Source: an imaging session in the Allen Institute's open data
# Two kinds of waiting in the inhibitory cells of visual cortex

A mouse runs in front of a motionless pattern of stripes. About every seven seconds the stripes turn and a drop of water arrives. Between drops nothing happens on the screen, yet this is when the inhibitory cells of its primary visual cortex part ways.

Near the top of the cortex, they grow steadily more active as the wait goes on, while a small opposing group fades. Some 150 µm deeper, they hold a report of the picture, and the report is unexpectedly literal. Seven in ten of these deep cells distinguish one grating from the same grating turned upside down, although only a quarter do so for the perpendicular grating. Drinking the water, which might be expected to excite many inhibitory cells, instead coincides with the quietest moment of their cycle. All this comes from one 15-minute session in one mouse, at the first stage of its training.

## The circuit and the experiment

Cortical inhibition comes from several families of cells, known from other work. Parvalbumin (PV) cells inhibit the cell bodies of excitatory neurons and become more common towards layer 4. Somatostatin (SST) cells inhibit dendrites and respond well to large, high-contrast patterns. VIP cells are concentrated in upper layer 2/3, and they and SST cells inhibit each other. Running can raise activity in all three families (Pakan et al., 2016, eLife).

In this 15-week-old female, inhibitory cells of all families carried the calcium indicator jGCaMP8s, so any family name given to a recorded cell below is a guess. The Allen Institute imaged a column 400 µm wide at eight depths from 40 to 310 µm, about 11 times a second. It yielded 371 cells once those at the image edges and likely duplicates between depths were removed. "Upper" means the 150 cells at 80–164 µm, and "deep" the 128 at 252–310 µm. Activity is given as ΔF/F, the fractional rise in fluorescence above a cell's baseline.

The protocol uses a static, full-screen grating (Garrett et al., 2020, eLife). Here it took four angles, 0°, 90°, 180° and 270°, and made a quarter turn 122 times, after waits of 5.8 to 11.6 s. Water followed each change by about 0.11 s, whatever the mouse did.

The mouse kept to a routine. It halved its running speed by 0.28 s, began licking at 0.9 s and set off again at about 2.2 s (all medians). It seldom licked ahead of the water, and may have been reacting to the delivery as much as to the stripes.

## Each change brings a burst

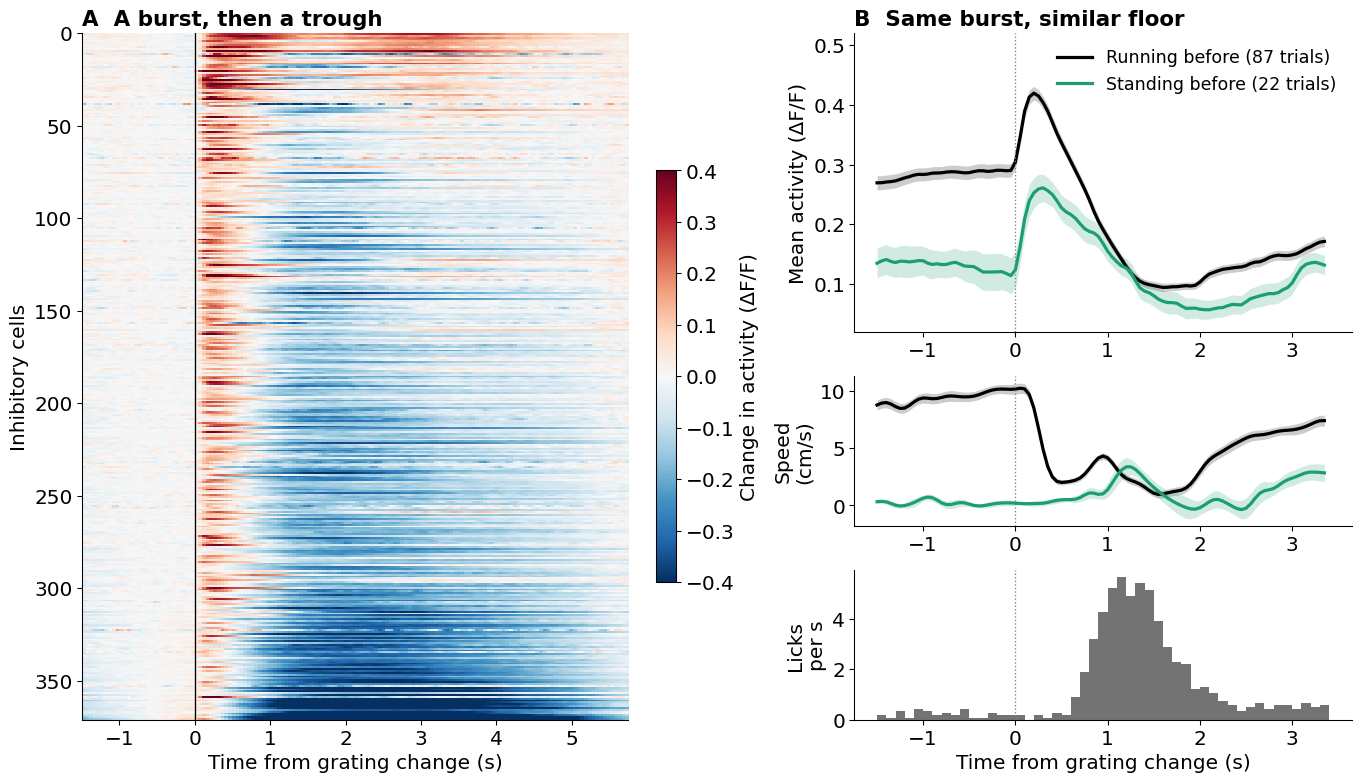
*A: each row is one cell's average response, relative to the second before the change. B: population activity and speed on running and standing trials, with licking on all trials. Bands in all figures are standard errors.*

A change excited 78% of the cells and suppressed 6%. The excited share was 64% when the glow of surrounding fibres was subtracted more strictly. The population reached half its peak in about 60 ms, before the water or the braking, and peaked near 0.2 s. The median burst was 0.15 in deep cells and 0.06 in upper cells.

Running roughly doubled the level from which the burst started but did not enlarge it: 0.11 when running, 0.12 when standing. Nor did the burst wear out, measuring 0.12 in both the first and last sixth of the session. The very first appearance of the grating, which brought no water, also produced one. This is probably ordinary visual excitation arriving from the thalamus and layer 4, although the later part of the burst could include a response to the water.

## Inhibitory cells fall quiet as the mouse stops to drink

Between 1.2 and 2.2 s after the change, 84% of cells were below their previous level and only 5% above it. Mean activity fell from 0.25 to 0.10. Firing, estimated from the slower calcium signal, was already down by two thirds at 0.5–0.8 s, before the usual first lick, and by about 80% at 0.8–1.5 s. Almost no cell grew brighter between the end of the burst and the period of licking.

That is surprising, because reward excited 83% of task-responsive VIP cells across the cortex in mice learning an auditory task (Szadai et al., 2022, eLife). A brief signal of that kind could hide within the visual burst. In that study the responses in visual cortex tended to be slow, so a late one could also be part of the climb described below. A closer parallel to the trough is in whisker cortex, where PV cells fire less on trials in which a mouse goes on to lick (Sachidhanandam et al., 2016, Cell Reports).

Much of the trough is a loss of the extra activity seen during running. When the mouse had been running, the population fell from 0.29 to 0.10. When it had been standing, the population fell only from 0.13 to 0.07. The cells thus drop to a similar floor from different heights, and that floor is about the level of ordinary rest. In 16 waits in which the mouse stood still for at least two seconds without licking, activity was 0.07, against 0.09 in the troughs of the same trials.

What stands out is how fast the cells get there. Across 25 brief halts in mid-wait, activity went from 0.19 to 0.20, and 26 short bouts of licking between rewards did not lower it either. These events are few and imperfectly matched to real drinking. Because the fall begins before the licking, drinking itself is unlikely to start it. One guess is that the abrupt switch from running to collecting water withdraws an arousal-related input that these cells share. Suppression following the visual burst could also be responsible.

## Upper cells climb through the wait

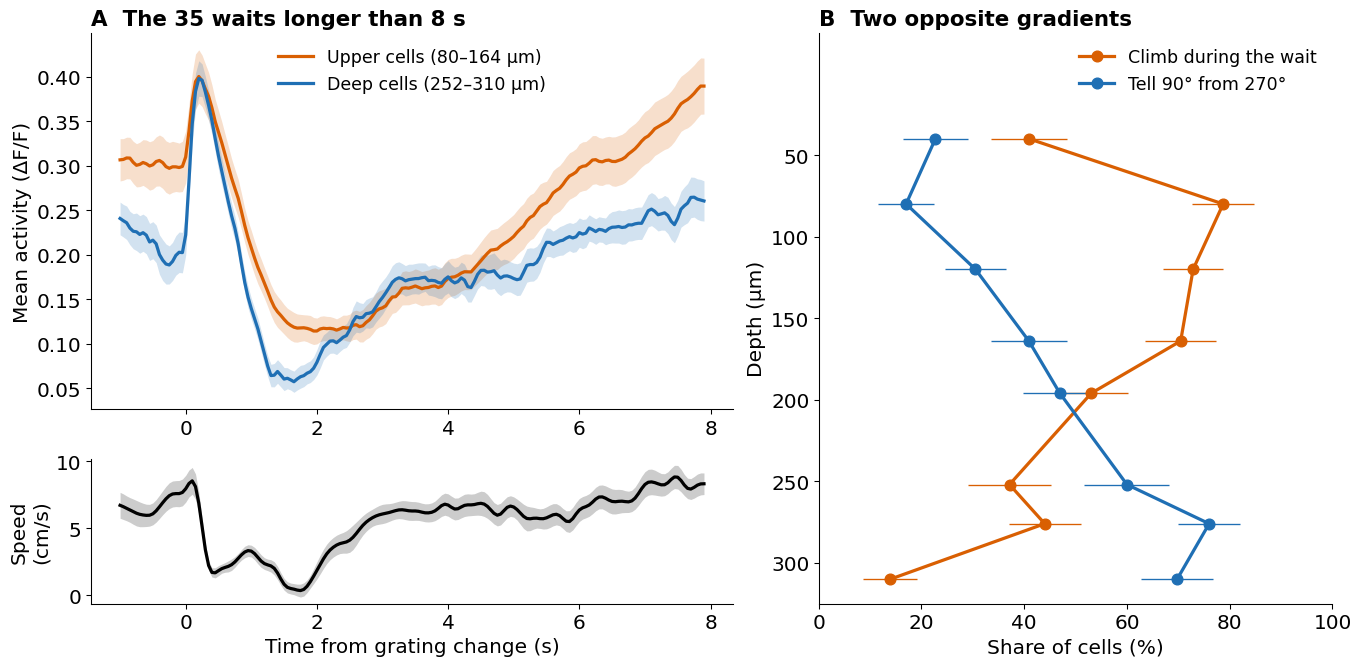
*A: upper and deep cells during long waits, with running speed. B: at each depth, the share of cells that climb and the share that distinguish two gratings of the same orientation.*

Deep cells recovered along with the mouse. They regained most of their activity by about 3 s, as running resumed, and rose only gently afterwards. Upper cells kept going. In waits longer than 8 s they averaged 0.12 in the trough, 0.16 at 3–4 s, 0.26 at 5–6 s and 0.36 at 7–8 s.

Climbing, meaning a reliable rise from the fourth second to about the sixth, occurred in 74% of upper cells and 32% of deep cells. The share peaked at 79% at 80 µm and fell to 14% at 310 µm. The shallowest cells, at 40 µm in layer 1, broke the trend with 41%. Climbing therefore belongs mainly to the band where VIP cells are known to be common.

In trained mice, VIP cells ramp up before an expected image, even when the animal stands still (Garrett et al., 2020). It is tempting to read this climb as expectation too. In its favour, momentary speed does not explain it: on 57 trials in which the mouse did not speed up, the rise was still 0.07, against 0.08 overall. Once the time since the change was allowed for, the preceding several seconds of running and licking accounted for only about 30% of it, although time and behaviour are hard to separate in so regular a routine.

Little else points to expectation. The climb did not clearly steepen over the session, did not adjust to the length of the previous wait, and did not predict how quickly the mouse next licked (all correlations about 0.1 or less in size). It was also weak and unreliable on 19 trials in which the mouse stayed still, at 0.03 against 0.09 on the rest.

The simplest reading is that upper cells slowly regain an active state that each rewarded change interrupts. Such a recovery would carry rough information about elapsed time without any learning. Whether later training builds anticipation on top of it is an open question.

## Seventeen cells move against the climb

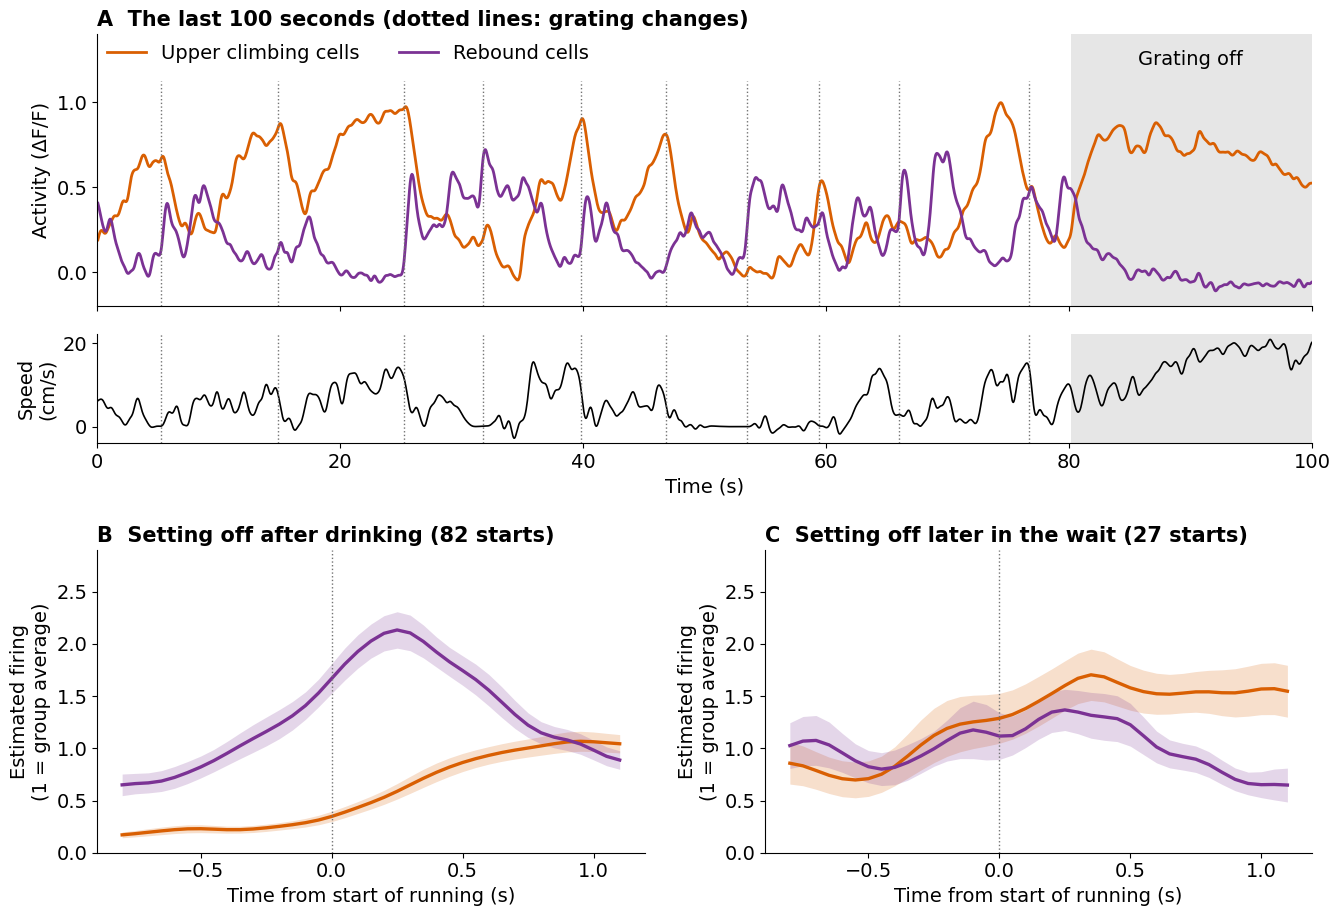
*A: the two groups at the end of the session, when their alternation was especially clear. B and C: their estimated firing at the start of running, early and late in the wait, relative to each group's average during the task.*

A few cells did the reverse, and they may be one end of a continuum rather than a separate class. Thirty-one declined while the others climbed, and 17 of these, about 5% of all cells, did so even before the glow of surrounding fibres was subtracted from their signal. Thirteen of the 17 lay at 120–196 µm. These "rebound cells" gave a burst four times that of the upper climbing cells (0.17 against 0.04). They dipped during drinking, though on average not to their level before the change, then peaked again at about 3.1 s and faded.

The two groups also opposed each other from moment to moment. With the average effects of trial time, grating, running and licking set aside, their fluctuations correlated at −0.50, where chance stayed within about ±0.13. The correlation was weaker, −0.21, with the surrounding glow left in. By comparison, cells that neither climbed nor declined moved with the climbers, at +0.67.

When the mouse set off after drinking, the two groups responded in turn. Rebound cells went first, more than doubling their estimated firing to a peak 0.25 s into the run. Climbers followed, rising from a fifth of their average rate to the full average within a second. Starts later in the wait raised the climbers' firing by the same amount, but drew only a small, unreliable surge from the rebound cells. On the 16 trials in which the mouse did not resume running, the rebound was absent.

Rebound cells also seemed to need the stripes. Before the first grating and after the last, their estimated firing was only 7% and 15% of its average during the task, even though the mouse was running fast. Sixteen of the 17 rose when the grating first appeared. When it was finally removed, the climbers jumped from 0.29 to 0.75, but this happened once, 3.5 s after a change, just when they were due to rise anyway.

This resembles the known rivalry between SST cells, which favour high contrast, and VIP cells, which high contrast suppresses (Millman et al., 2020, eLife). A plausible mechanism is that a fresh grating gives SST-like cells the advantage when running resumes. As their visual drive adapts, VIP-like cells escape and climb. If so, inhibition of excitatory cells' dendrites would ease as the next change approaches. One observation does not fit: the first grating of the session did not suppress the climbers (0.23 before, 0.25 after). Opposite responses to a common input could also produce this pattern without the groups inhibiting each other.

## Deep cells seem to report where the stripes lie

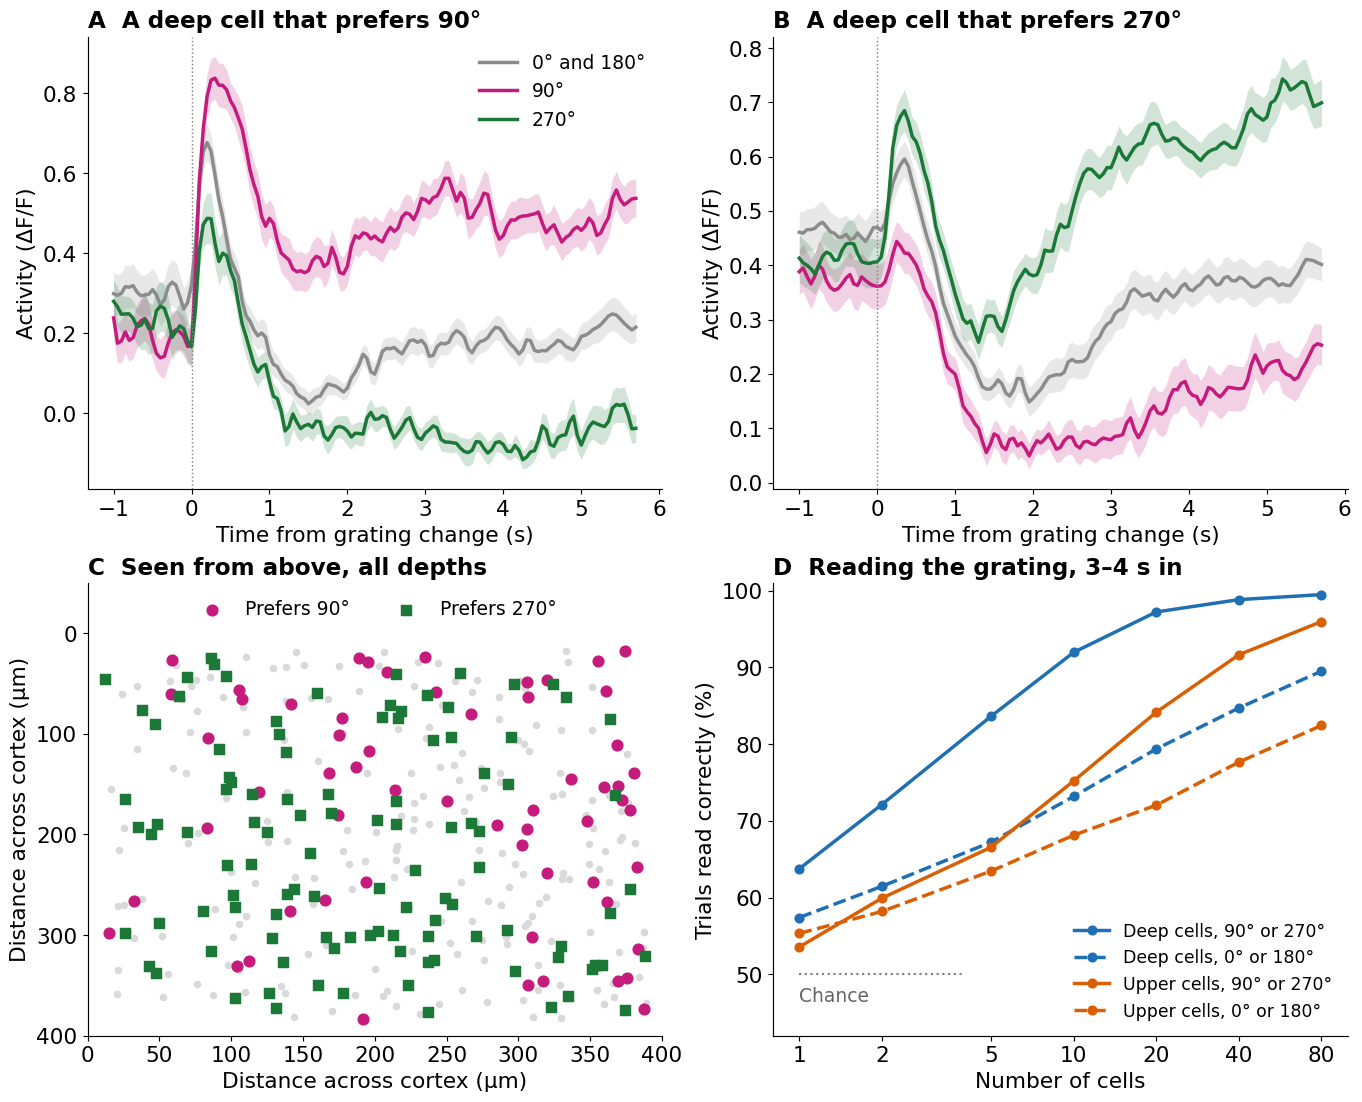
*A and B: two of the most selective cells. C: preferences across the cortical surface, with unselective cells in grey. D: accuracy on held-out trials for random sets of cells.*

Gratings at 90° and 270° have the same orientation. Since they do not move, they should differ only in where the light and dark stripes fall, which is called spatial phase, although the images themselves were not available to confirm this. A cell that cared only about orientation would treat them alike.

Yet from 3 s to nearly 6 s after the change, 45% of all cells distinguished them: 70% of deep cells and 29% of upper cells. Among selective deep cells the median difference was 0.20, as large as the deep population's whole average activity at that time. For some, the two gratings gave the highest and lowest responses, with the perpendicular ones in between. Orientation itself was distinguished by 40% of cells and showed little dependence on depth (41% deep, 37% upper).

The preferences were stable between the two halves of the session, correlating at 0.78. They ran both ways, with 107 cells favouring 270° and 59 favouring 90°, so overall screen brightness cannot explain them. They survived allowance for running speed and for surrounding fibres. Shared fluctuations hid some selectivity in upper cells, but removing these still left a gap, 73% against 43%.

Few cells were needed to read this signal. Ten random deep cells identified which of the two gratings was showing on 92% of held-out trials, and twenty on 97%. It took forty upper cells to reach 92%. Ten deep cells read orientation less well, at 81%. The cells also carried running speed: ten from any depth captured 18% of its variance, and all 371 captured 55%.

The whole population identified 90° or 270° on at least 97% of trials from half a second to beyond five seconds. That includes the trough, so these cells fall quiet without losing their message.

PV cells are broadly tuned to the orientation of moving gratings, though they have individual preferences and are wired most strongly to excitatory cells that share them (Znamenskiy et al., 2024, Neuron). The deep cells here may be largely PV cells that inherit a preference for light or dark at particular places from thalamic or layer 4 input. The consequence would be that a still image leaves a lasting, image-specific pattern of inhibition.

The other pair of gratings, 0° and 180°, was distinguished by only 20% of all cells and 26% of deep cells. Perhaps its stripe edges fell less favourably on the part of the scene that this column views. Eye movements across those stripes could also have blurred the difference.

## The preference tilts across the cortex

Among selective cells, the share favouring 90° rose from about a quarter in the third of the field at one side to just over half in the third at the other, a slope steeper than in any of 2,000 shuffles of the trials. The tilt was clearest in deep cells, and it is only a bias. Selective cells within 75 µm of each other across the surface agreed just 57% of the time, against 54% for any two.

The fibres between the cells showed the same tilt. They also showed a second one for 0° against 180°, running in a different direction, roughly 120° from the first (plausibly anywhere from 80° to 150°). The cells' own first tilt survived removal of everything they shared with those fibres, but their second did not.

Tilts in different directions are what perpendicular stripes should produce on the cortex's map of visual space, as neighbouring patches look at different parts of a stripe. Mouse visual cortex also contains domains that favour light or dark (Tring et al., 2022, Nature Communications), which could contribute. Receptive fields were not mapped here, so both explanations remain guesses.

## The previous grating shapes the burst but leaves little memory

The population burst was about a third larger after a 270° grating than after a 90° one (0.13 against 0.10), even though the same two new gratings followed both. The difference held after allowing for the preceding level of activity. Whether the previous grating was 0° or 180° made no difference, and neither did the length of the wait. Deep cells also burst more on entering 90° than 270° (0.19 against 0.14). Both asymmetries would follow if this patch of cortex responds more to one direction of local brightness change than to the other.

Whether the old grating had been 90° or 270° could still be read on 95% of trials 2–3 s after it had gone. This looks like memory, but it is probably mostly calcium clearing from cells that had been active. The old pattern faded smoothly, halving in just over a second, and did not reverse as an afterimage would. In estimated firing it shrank to about 6% of its former strength within a second, and the readout at 2–3 s was only 66%.

## What this suggests

At the start of training, inhibition in this column is already divided in its work. Deep cells keep reporting the image, probably down to where its stripes lie. Upper cells mainly build up between one change and the next, most clearly when the mouse runs, with a small group moving against them. Neither the burst nor the climb clearly grew during the session, so these may be conditions that learning starts from, although the mouse's earlier exposure is unknown.

Two limits matter most. Every change brought water, so vision, reward and stopping cannot be fully separated. And no pupil, eye or brain-movement measurements were available, so arousal is inferred from behaviour alone, and small shifts of focus during licking could add to the trough. The most direct test of the account would be molecular labelling of these same cells, which should find the climbers rich in VIP, the rebound cells in SST, and the deep readers of stripe position in PV.

